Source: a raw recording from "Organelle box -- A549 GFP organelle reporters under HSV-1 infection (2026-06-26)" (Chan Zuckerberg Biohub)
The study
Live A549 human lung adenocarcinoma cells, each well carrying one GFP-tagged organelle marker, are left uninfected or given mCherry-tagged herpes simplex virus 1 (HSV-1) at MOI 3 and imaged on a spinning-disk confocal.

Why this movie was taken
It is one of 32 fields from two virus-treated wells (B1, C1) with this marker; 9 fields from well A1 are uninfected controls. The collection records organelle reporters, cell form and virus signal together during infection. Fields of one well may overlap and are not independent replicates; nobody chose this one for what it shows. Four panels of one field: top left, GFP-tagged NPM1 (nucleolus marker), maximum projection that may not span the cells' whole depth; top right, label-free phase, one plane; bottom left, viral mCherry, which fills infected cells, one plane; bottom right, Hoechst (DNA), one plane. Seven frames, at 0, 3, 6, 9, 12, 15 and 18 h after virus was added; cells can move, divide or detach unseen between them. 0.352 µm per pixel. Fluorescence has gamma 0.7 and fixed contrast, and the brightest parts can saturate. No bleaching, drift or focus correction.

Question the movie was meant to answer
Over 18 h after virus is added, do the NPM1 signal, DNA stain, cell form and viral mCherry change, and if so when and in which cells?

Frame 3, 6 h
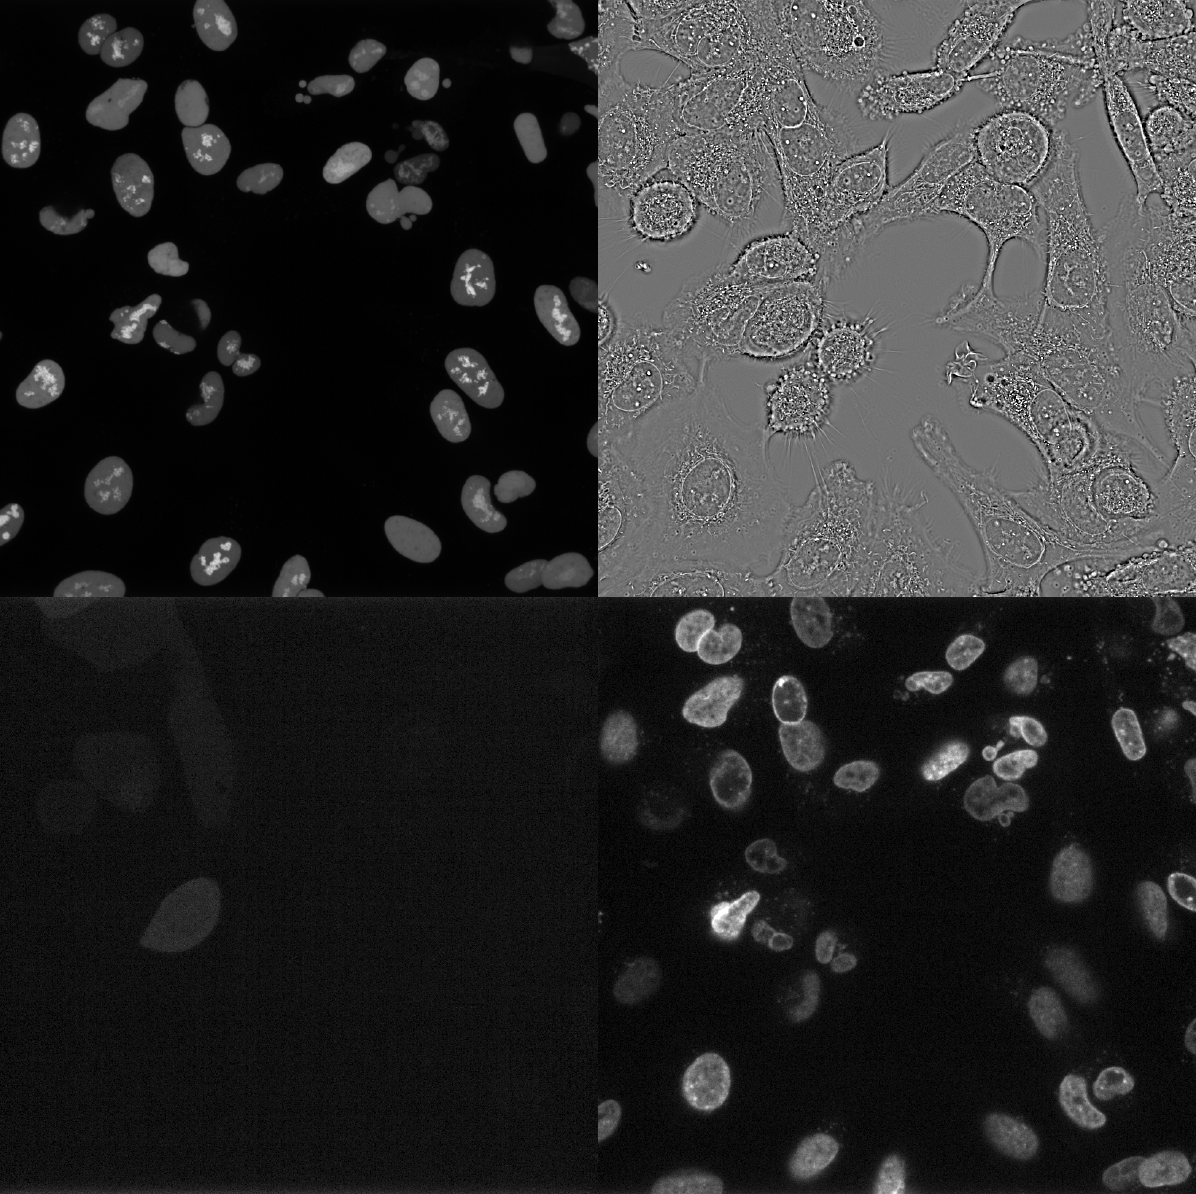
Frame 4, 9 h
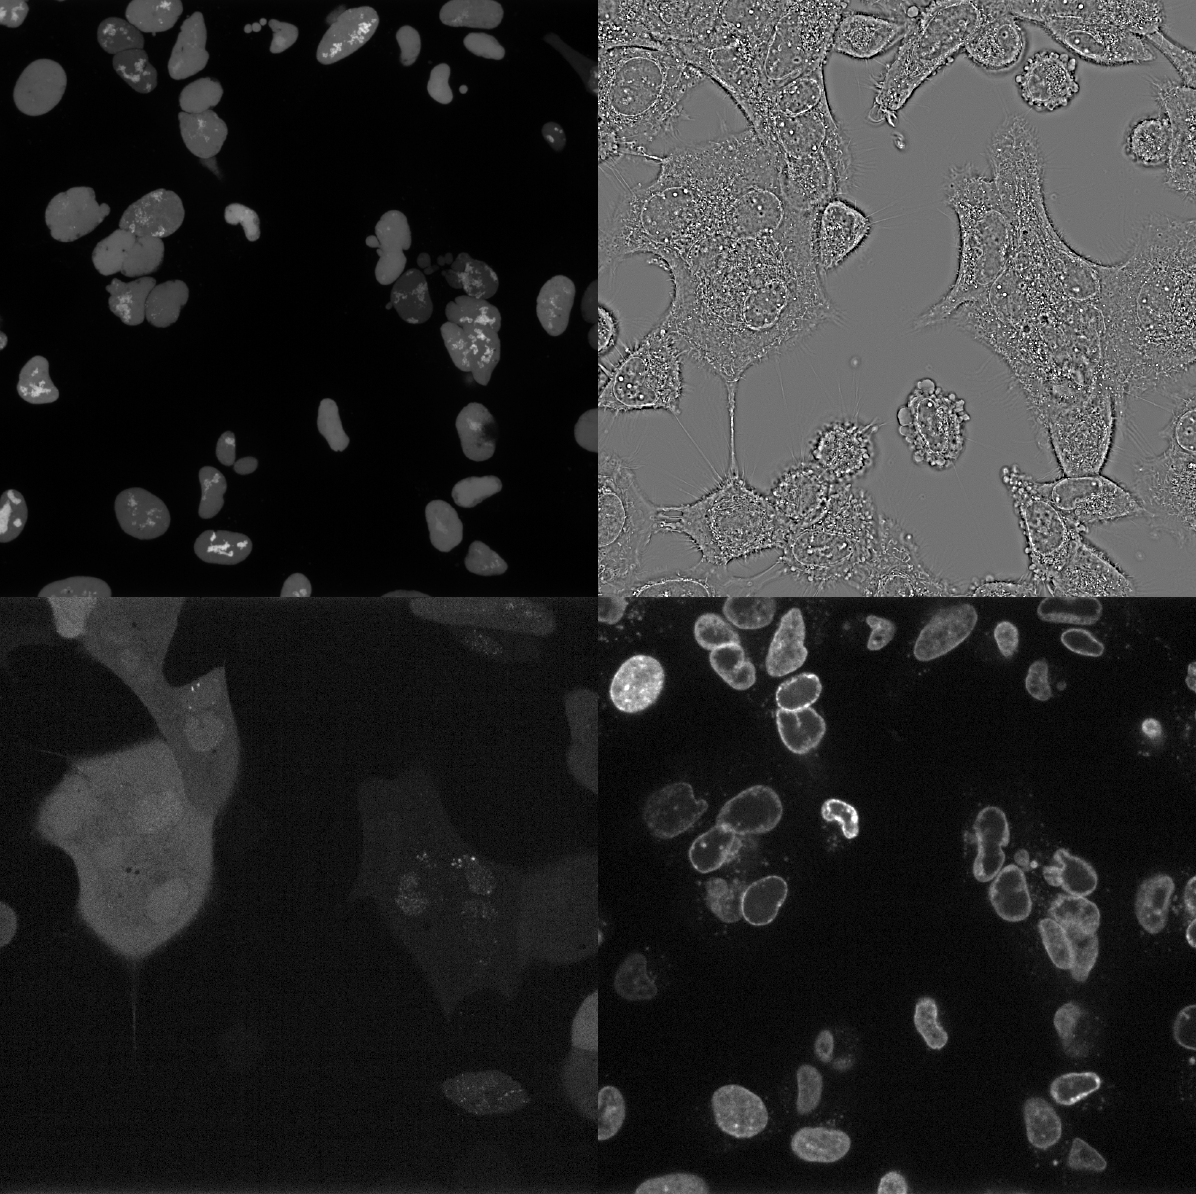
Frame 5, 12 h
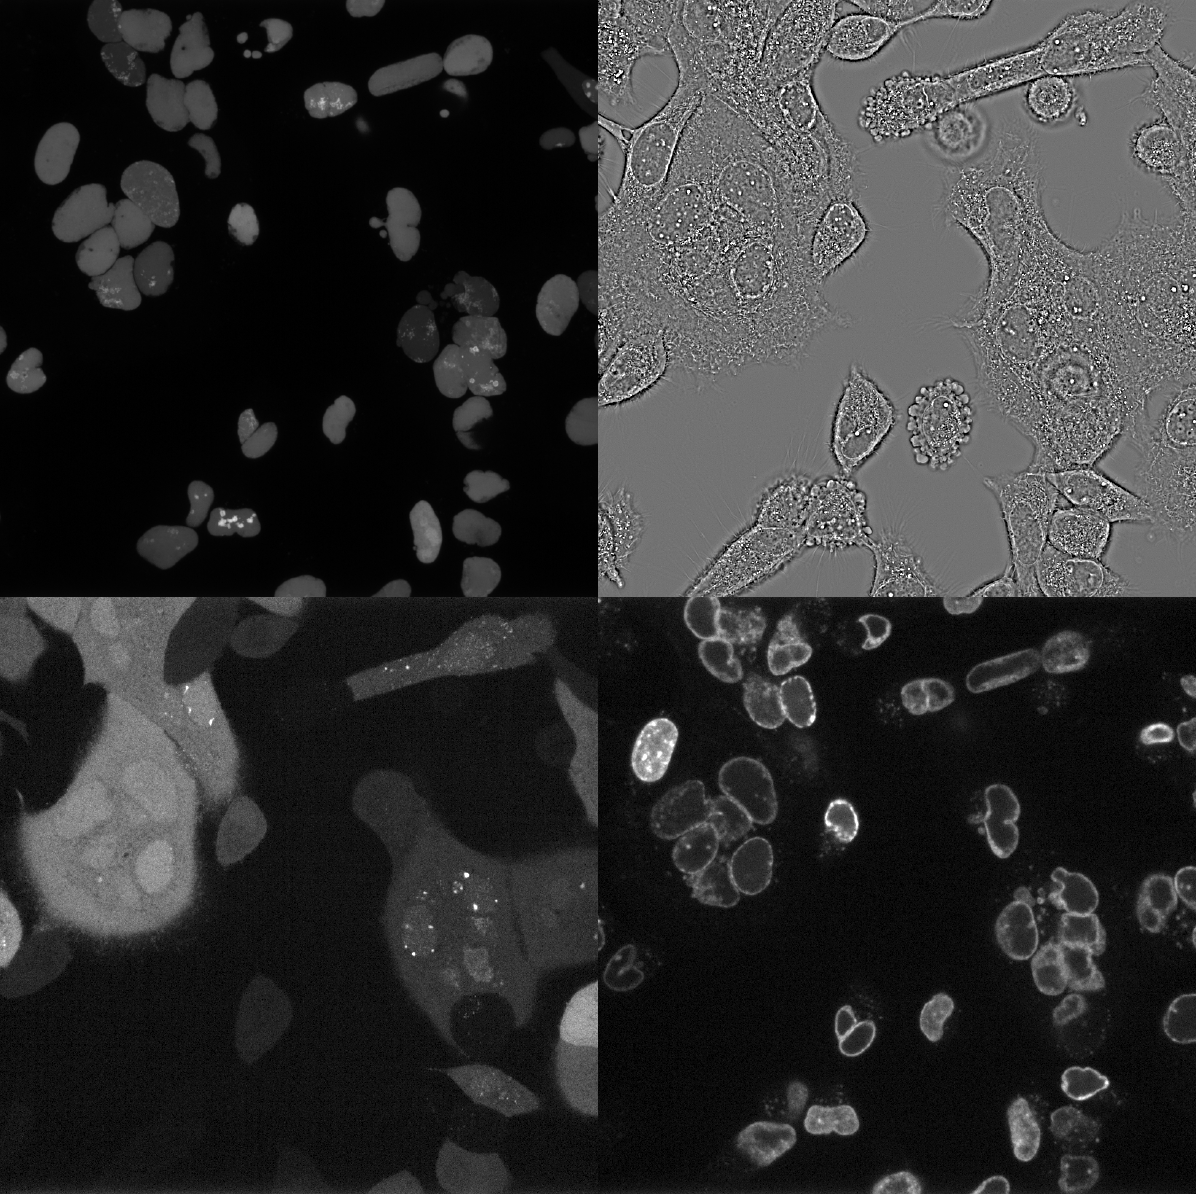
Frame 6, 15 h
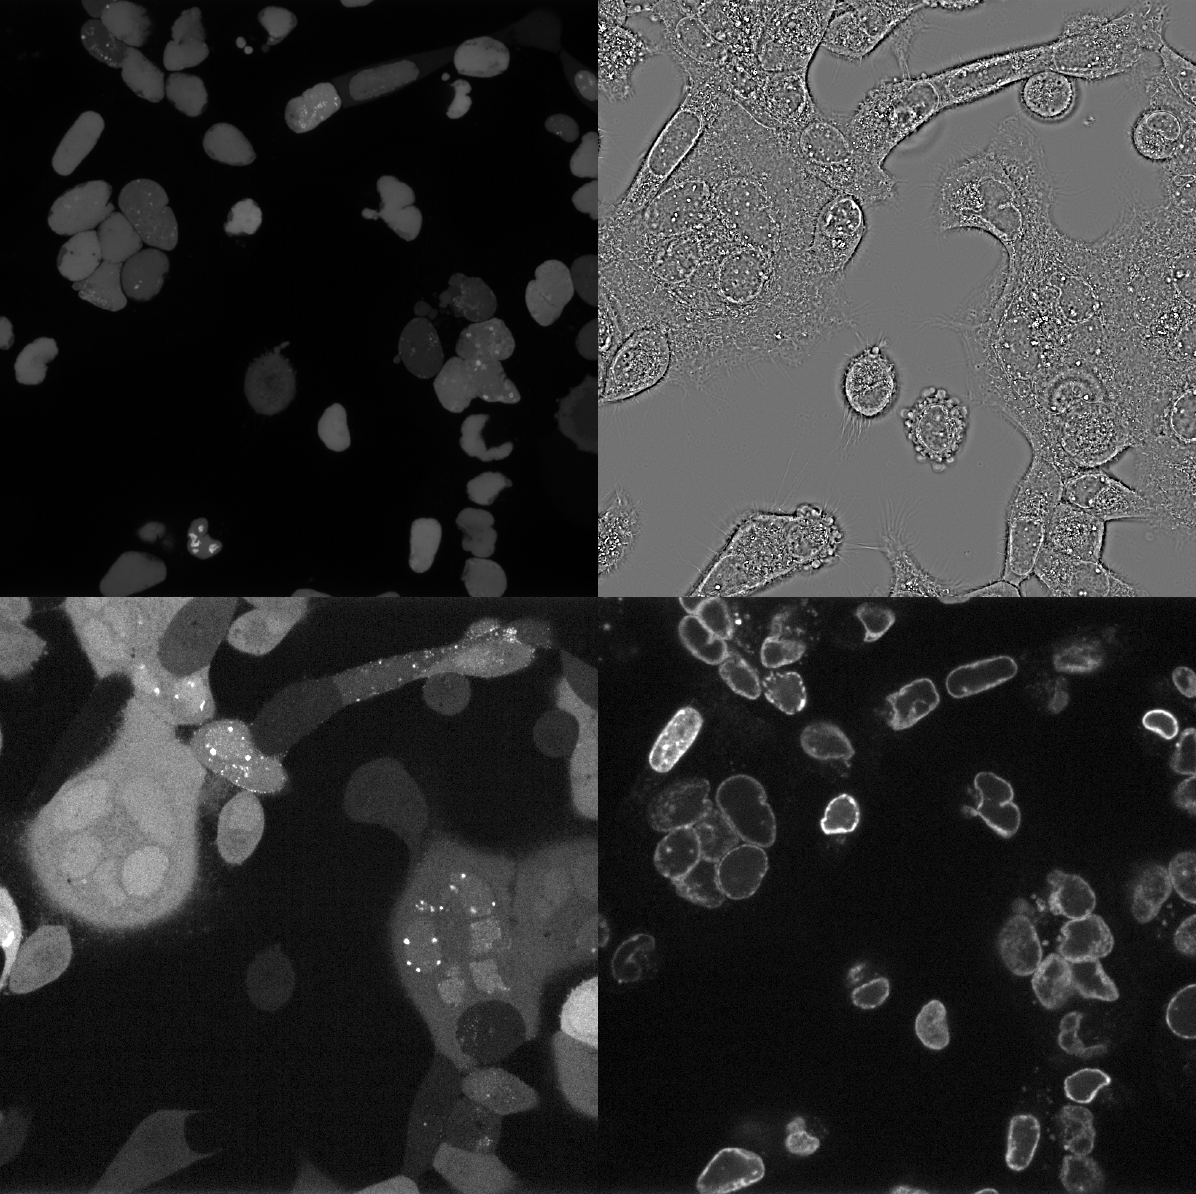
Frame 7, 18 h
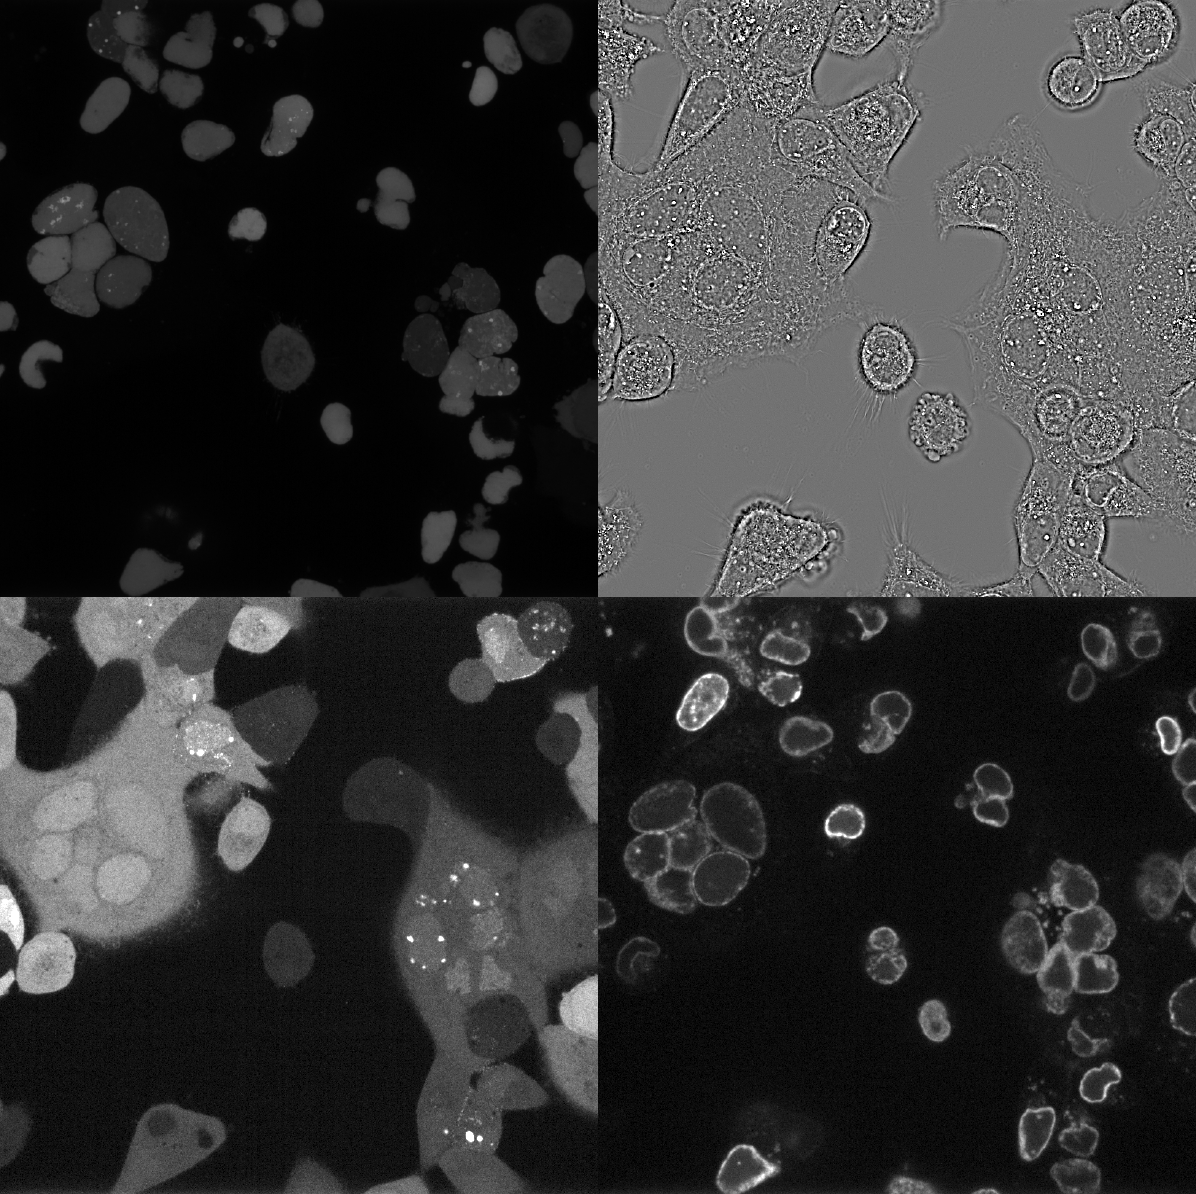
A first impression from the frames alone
Two forms of viral reporter: bright diffuse mCherry without foci, and dimmer mCherry with bright foci. Seen: the left-hand body has the strongest cytoplasmic mCherry over a large area, yet it is almost free of bright grains from 9 to 15 h. The right-hand group and the long upper cells are several-fold dimmer in the cytoplasm but carry bright foci from 9 h. If foci were simply aggregates formed at high reporter level, the brightest body should contain most of them. Inference: the two groups may differ in infection stage or route (replication without capsid assembly against assembly), in host state, or in the virus they received, such as a variant whose reporter is cleaved or expressed as free protein. I do not know whether the reporter is free or fused to a virion protein, and that decides which reading is possible.

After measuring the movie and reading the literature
Brightest virus-infected body lacks the usual bright dots
In cells infected with a red-tagged herpes virus, one large fused body glows bright yet stays almost free of red dots in the imaged plane, while a dimmer fused body gathers dots mostly over its nuclei; other bright cells do have dots, so brightness alone does not decide.

Tests that would settle the cause could not be run: the construct is not named, mCherry is one plane, and there is no capsid stain or virus isolate. The reader's interpretation therefore stays open.

What is seen is a contrast between one left-hand body, one right-hand body and the elongated cells. With the gamma undone, the left body is 4.2-fold brighter than the right at 9 h and 2.3-fold at 18 h, yet shows one focus per frame against 34, 29, 22 and 21. Pasting the right foci into the left body recovered 8 of 34 at 9 h, 14 of 29 at 12 h, 18 of 22 at 15 h and 16 of 21 at 18 h. The early absence could be masking; the late absence is real in this plane, but foci above or below it are not excluded. Saturation makes late focus brightness a lower limit. The mCherry panel is not projected or averaged, so projection did not create the foci; the nuclear mask is from projected GFP, so 'inside the nucleus' is a 2D overlap (15 of 21 to 27 of 34). Fine grains become fewer, larger spots, enriched near the nuclear edge at 15-18 h only.

The wider rule, bright means no foci, fails. Three bright segments beside the left body carry 2-6 foci at 15 h. At 9 h the main field does show an inverse relation, but 0 of 3 other infected fields do and one shows the opposite. At 12-18 h a relative threshold gives no inverse relation in 12 of 12 field-times at p below 0.05, and a positive one in only 3. An apparent positive trend at a fixed threshold was largely a threshold effect. Bright focus-free nuclei are nonetheless common: 10 of 11 at 12 h, 21 of 56 segment-times at 15-18 h. Both forms occur in 4 of 4 infected fields, neither in 1 of 1 uninfected field.

Stage alone explains the left body poorly: its NPM1 is already more dispersed at 9 h. I favour variable partition of a VP26-like fusion reporter between soluble and nuclear assembled pools (about 55%, inferred), as in PMC3432071 and PMC4664988. A mixed virus stock (about 15%) gains from a nucleus/cytoplasm difference in both B1 fields at 18 h and loses from none in C1. Free mCherry with non-capsid accumulations is about 15%. Left as new is one bright, focus-free fused body: a small new case of a known kind.

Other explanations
1. Mixed virus (fusion and free mCherry, or a non-assembling variant), about 15%. For: persistent absence in the left body; its lower nucleus/cytoplasm ratio; lower ratio in focus-free nuclei at 18 h in 2 of 2 B1 fields (p 0.03 each, uncorrected). Against: not in 0 of 2 C1 fields, where three field-times run slightly the other way (1.04-1.06 v 1.11-1.18, not significant); intermediate cells with one or two foci. Reported reversion is to non-fluorescent virus. Inheritance untested.
2. Free mCherry throughout, foci being lysosomal or other non-capsid accumulation, about 15%. For: caption; some grains lie outside nuclei. Against: 15/21 to 27/34 right-body foci over nuclei; this is a 2D overlap with a maximum-projected GFP mask, so some could lie above or below a nucleus.
3. Out-of-plane or masked foci in the left body, about 10%. For: mCherry is one plane and most 9 h foci would be missed. Against: 18/22 and 16/21 recovered at 15-18 h; left nuclei sharply outlined in Hoechst.
4. Stage only, left too early, about 5%. Against: brighter, NPM1 more dispersed at 9 h (nuclear CV 0.24 v 0.51), and still focus-free at 18 h. A later or arrested stage is not excluded.
Noise or background fluorescence as source of the right-body foci: rejected (no foci in A1_1).

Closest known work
Nearest: PMC3432071 (opened, passages). Fluorescent-protein-tagged VP26 in HSV-1; cells classed as none, single capsids, grainy, or nuclear aggregates; aggregate fraction depends on tag, cell type and time; aggregates often lack capsids. Same: grainy nuclei and large nuclear spots coexisting. Differs: known tag, Vero among several cell types. Left as new: only a bright multinucleate body that stays focus-free in one plane beside focus-bearing cells, n = 1 body measured, not described in the passages read.
PMC4664988 (opened, passages): review; VP26 aggregates ('assemblons') are dead-end accumulations, increasing with expression and dimerisation.
PMC5977239 (opened, passages): HSV-2 VP26-mNeonGreen; earlier fusions aggregated and some reverted to non-fluorescent virus.
PMC12153267 (opened, passages): Us11-Venus HSV-1; progeny and nucleocapsid maturation only above a late-protein threshold. Differs: sorted cells, high reporter went with maturation.
PMC7948757 (opened, passages): gC-mCherry staging; gC is juxtanuclear and membrane-bound, unlike these foci.
PMC12716837 (opened, passages): eYFP-VP26 nuclear puncta and capsid clusters in some mutants.

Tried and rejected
- Low fixed threshold (40): 114-186 'foci' in the left body at 12-18 h, which is level-dependent noise (SD 16-22); dropped.
- A fixed threshold of 150 gave positive level-focus correlations at 12-18 h in 12 of 12 field-times, 6 with p below 0.05 (rho 0.10-0.57). That threshold favours bright cells. With a relative threshold (over 50% of local level and over 6 SD) rho is -0.16 to 0.55, positive with p below 0.05 in 3 of 12, negative in 0 of 12. So I do not claim that foci rise with level.
- At 9 h the main field does show the reader's inverse relation (rho -0.47, p 0.03), 0 of 3 others do, and C1_11 shows the opposite (0.50, p 0.02). Tests uncorrected.
- Negative-peak control: up to 6 nuclear segments in a field-time at late hours, so some single-focus nuclei are noise or cell edges; some flagged peaks lie on cell borders and the left body's nuclei are partly merged.
- Nucleus/cytoplasm ratio as a marker of a second virus: 2 of 2 B1 fields at 18 h, 0 of 2 C1 fields.

